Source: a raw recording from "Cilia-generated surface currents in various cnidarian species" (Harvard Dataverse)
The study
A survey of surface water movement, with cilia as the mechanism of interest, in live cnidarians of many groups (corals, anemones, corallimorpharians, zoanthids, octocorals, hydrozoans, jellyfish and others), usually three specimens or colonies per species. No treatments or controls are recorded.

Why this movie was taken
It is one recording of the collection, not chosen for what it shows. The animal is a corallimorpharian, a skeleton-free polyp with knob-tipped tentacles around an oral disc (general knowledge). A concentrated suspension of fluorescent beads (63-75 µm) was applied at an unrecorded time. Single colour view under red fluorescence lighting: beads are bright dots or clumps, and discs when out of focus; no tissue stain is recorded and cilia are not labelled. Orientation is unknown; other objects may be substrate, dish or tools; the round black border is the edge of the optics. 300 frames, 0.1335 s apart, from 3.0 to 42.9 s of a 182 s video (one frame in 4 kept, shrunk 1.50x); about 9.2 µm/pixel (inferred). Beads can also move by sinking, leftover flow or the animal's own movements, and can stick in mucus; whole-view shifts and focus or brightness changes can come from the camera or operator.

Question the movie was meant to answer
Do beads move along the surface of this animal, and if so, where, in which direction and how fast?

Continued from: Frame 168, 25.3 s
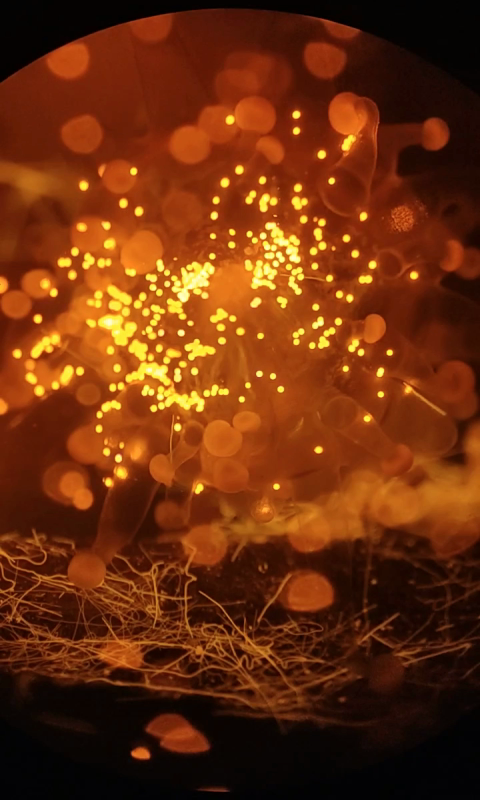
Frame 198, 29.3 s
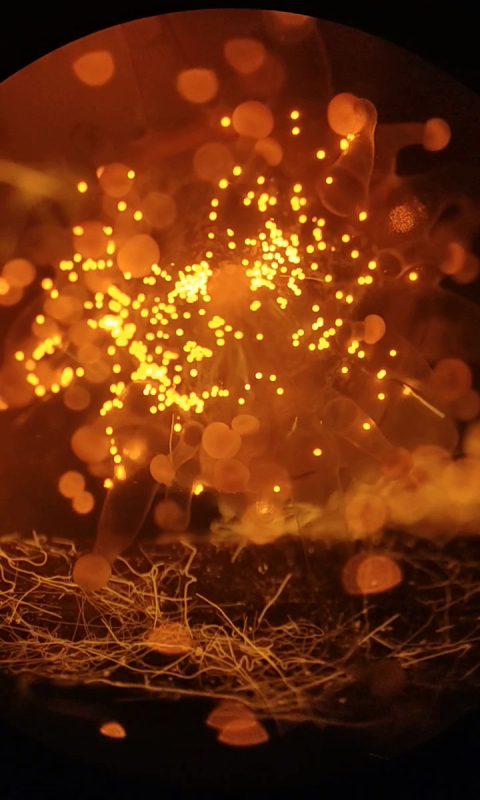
The oral disc's inward lane on the near flank becomes active again. A bead starting at its outer edge runs about 0.6 mm to the rim of the presumed mouth, averaging 0.15 mm/s and speeding up to about 0.25 mm/s as it nears. Several others move in at about 0.03-0.06 mm/s, while outward beads creep at about 0.025-0.06 mm/s. The polyp can therefore still deliver beads quickly long after the early convergence. The surrounding water is now slower than the fast bead, so this flow probably has a local driver such as cilia, though an eddy close to the disc could also accelerate it.

The small group below the pale dome rearranges by about 50-70 µm, and beads beside a lower-flank acrosphere shift by nearly 0.1 mm into a straighter file. The acrosphere moves with them, so tentacle movement probably carries that file. The acrosphere above the fibres eases another 50 µm, smoothly and without a stroke.

Out-of-focus beads over the substrate travel sideways at about 0.12-0.14 mm/s, and those beyond the upper flank at about 0.13-0.16 mm/s. One smaller disc goes the opposite way at about 0.09 mm/s, so opposing flow exists.

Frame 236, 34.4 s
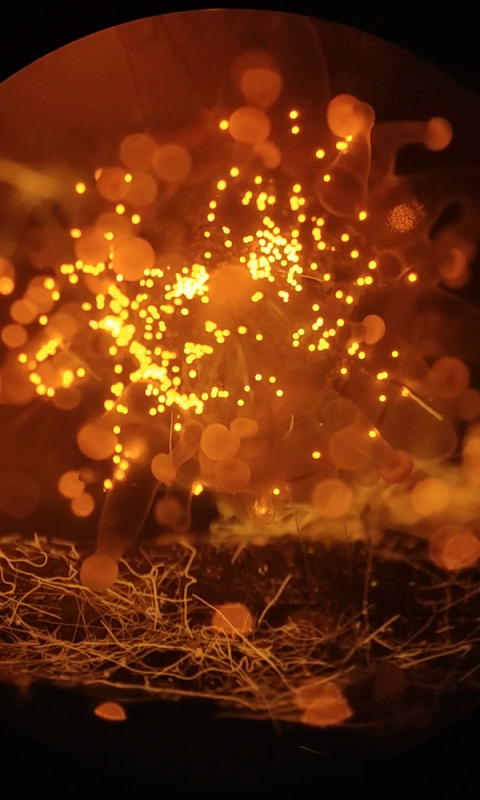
The oral disc's circulation slows again. On the near flank beads still leave the presumed mouth outward at about 0.025-0.06 mm/s, but inward movement falls to about 0.04 mm/s, with no fast run. The facing group stays packed at the rim. The polyp now mostly retains its beads, and the slow drift could be weak ciliary drag, water or the tissue itself moving.

One bead on the far lower-flank stalk creeps another 90 µm toward the acrosphere, at about 0.02 mm/s. That persistence fits outward ciliary transport through mucus, yet sliding under gravity remains possible.

The polyp itself continues to relax slightly. Upper-flank acrospheres ease about 40-65 µm downward and outward, and nearby beads shift about 40 µm the same way, so tissue movement probably carries those beads. On the far flank an acrosphere that had been extending outward now sinks by about 50 µm, and the one above the fibres eases another 60-70 µm with the water. Tentacles shifting in different directions make passive bending alone less convincing; slow muscle relaxation may contribute.

Out-of-focus beads over the substrate drift at about 0.1-0.18 mm/s, and the small disc that opposed them now barely moves sideways, so evidence for a counterflow there weakens.

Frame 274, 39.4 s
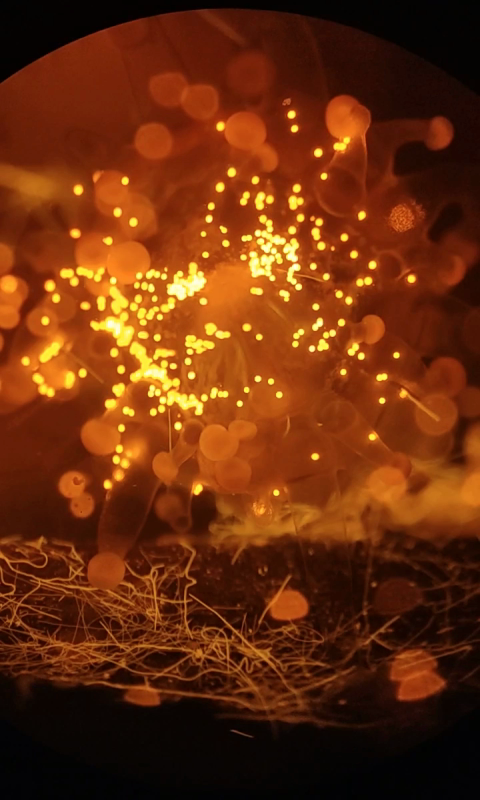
The polyp continues to relax slowly, and tissue movement now accounts for much of the bead motion. Upper-flank acrospheres ease about 35-50 µm downward or outward, nearby beads shift 20-40 µm the same way, and the far-flank acrosphere sinks another 55 µm. The acrosphere above the fibres still eases with the water, about 50-65 µm. This slow, unequal movement fits muscle relaxation or turgor change better than drag alone.

The oral disc's circulation persists only faintly. Near-flank beads drift outward from the presumed mouth at about 0.02-0.03 mm/s, and inward creep at its outer edge is about 0.02 mm/s, so no fast delivery occurs. The dense clump across the mouth hardly moves. The far lower-flank stalk bead nearly stalls, moving about 30 µm, so its creep was not steady outward ciliary transport.

Out-of-focus beads over the substrate drift sideways at about 0.07-0.15 mm/s, while those beyond the upper flank drift obliquely at about 0.1-0.13 mm/s. The small disc at the bottom has joined this drift, but a loose fibre beneath it travels the opposite way at about 0.1 mm/s. Opposing flow therefore persists, its driver unresolved.

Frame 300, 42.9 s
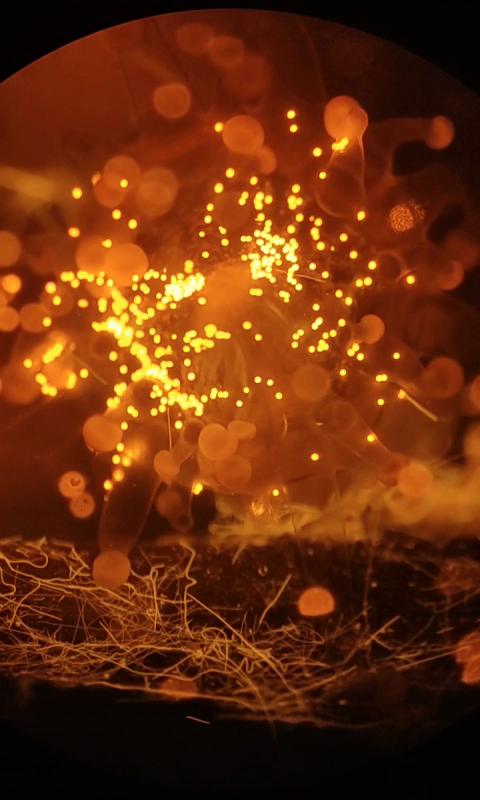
The polyp keeps relaxing slightly while its oral disc retains most beads. An upper acrosphere eases about 45 µm, nearby beads shift 10-20 µm outward, and the acrosphere above the fibres moves another 50 µm or so, so tissue carries some beads. The far lower-flank stalk bead has stopped, as expected if mucus or contact holds it.

One path on the near flank still runs inward: a bead moves about 0.16 mm toward the presumed mouth at roughly 0.08 mm/s, and another at about 0.04 mm/s. The disc's transport has therefore weakened, not ended.

Out-of-focus beads over the substrate drift at about 0.07-0.15 mm/s, those beyond the upper flank at about 0.1-0.15 mm/s, and the loose fibre travels the opposite way at about 0.12 mm/s. Circulation continues.

The recording thus shows repeated inward runs at about 0.1-0.3 mm/s, with slower outward return beside the mouth, against a background of held beads. Delivery becomes rarer and slower after about 30 s. Ciliary vortices are a likely driver because the lane persists and paths converge from opposite sides, but leftover flow is not excluded and ingestion was never seen.

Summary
The polyp spreads an oral disc, ringed by knob-tipped tentacles, within circulating water. Beads move along it repeatedly. From 3 to about 30 s single beads run toward the presumed mouth at about 0.1-0.3 mm/s, mainly along one near-flank lane, and until about 12 s also from the opposite side below the mouth. Near the rim many stop or turn and drift outward over the near flank at about 0.03-0.1 mm/s, so this side works as a loop. Most other beads stay held, probably by mucus or contact. Between about 5 and 11 s a group of out-of-focus beads passed across the mouth and onward; it was not swallowed.

After about 30 s inward movement is rarer and slower (0.02-0.08 mm/s). Some acrospheres ease slowly through the whole movie, and later the tissue visibly carries nearby beads. Water over the substrate slows from about 0.4 to about 0.1 mm/s. No capture stroke or ingestion was seen.

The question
Yes, beads move along the surface, but along particular paths. The clearest is inward along the near flank to the mouth rim (for example 16.5-18.9 s, nearly 0.5 mm at 0.2 mm/s; 28-30 s, peaking near 0.25 mm/s), with slower outward return beside it. Opposed arrivals at 9-12 s, one side travelling against the water over the substrate, and a lane still fast while that water slows, favour cilia. Leftover or convective eddies are not excluded. One bead crept outward along a far lower-flank stalk at 0.02-0.03 mm/s, then stopped; gravity could explain that.

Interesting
First, the polyp seems to bring beads to the mouth edge and send them back. In other hexacorals, cilia create vortices of 0.2-0.5 mm beside the mouth [PMC13319206; PMC7200650]. In another specimen of this species, beads circle up to two and a half times in small orbits beside the mouth. I am confident of the in-and-out movement, less so of its driver. Arresting cilia reversibly, as done in corals [PMC7200650], should stop the loop but not the background drift.

Second, flank beads condensed into clusters and chains between 3.0 and 42.9 s. Recirculation may deposit beads where mucus or stagnant zones hold them. The pattern is clear; the mucus is a guess. Labelled lectin would show strands, and a mucolytic should prevent chains.

Third, tentacles made no capture movement while beads rested on stalks, perhaps because inert beads lack prey cues. Confidence is low. Beads coated with prey extract would test this.

Fourth, a finely speckled, probable acrosphere came into view between about 12 and 16 s. Its grains, smaller than the beads, could be stinging capsules, pigment or symbiotic algae; a tissue squash would tell.

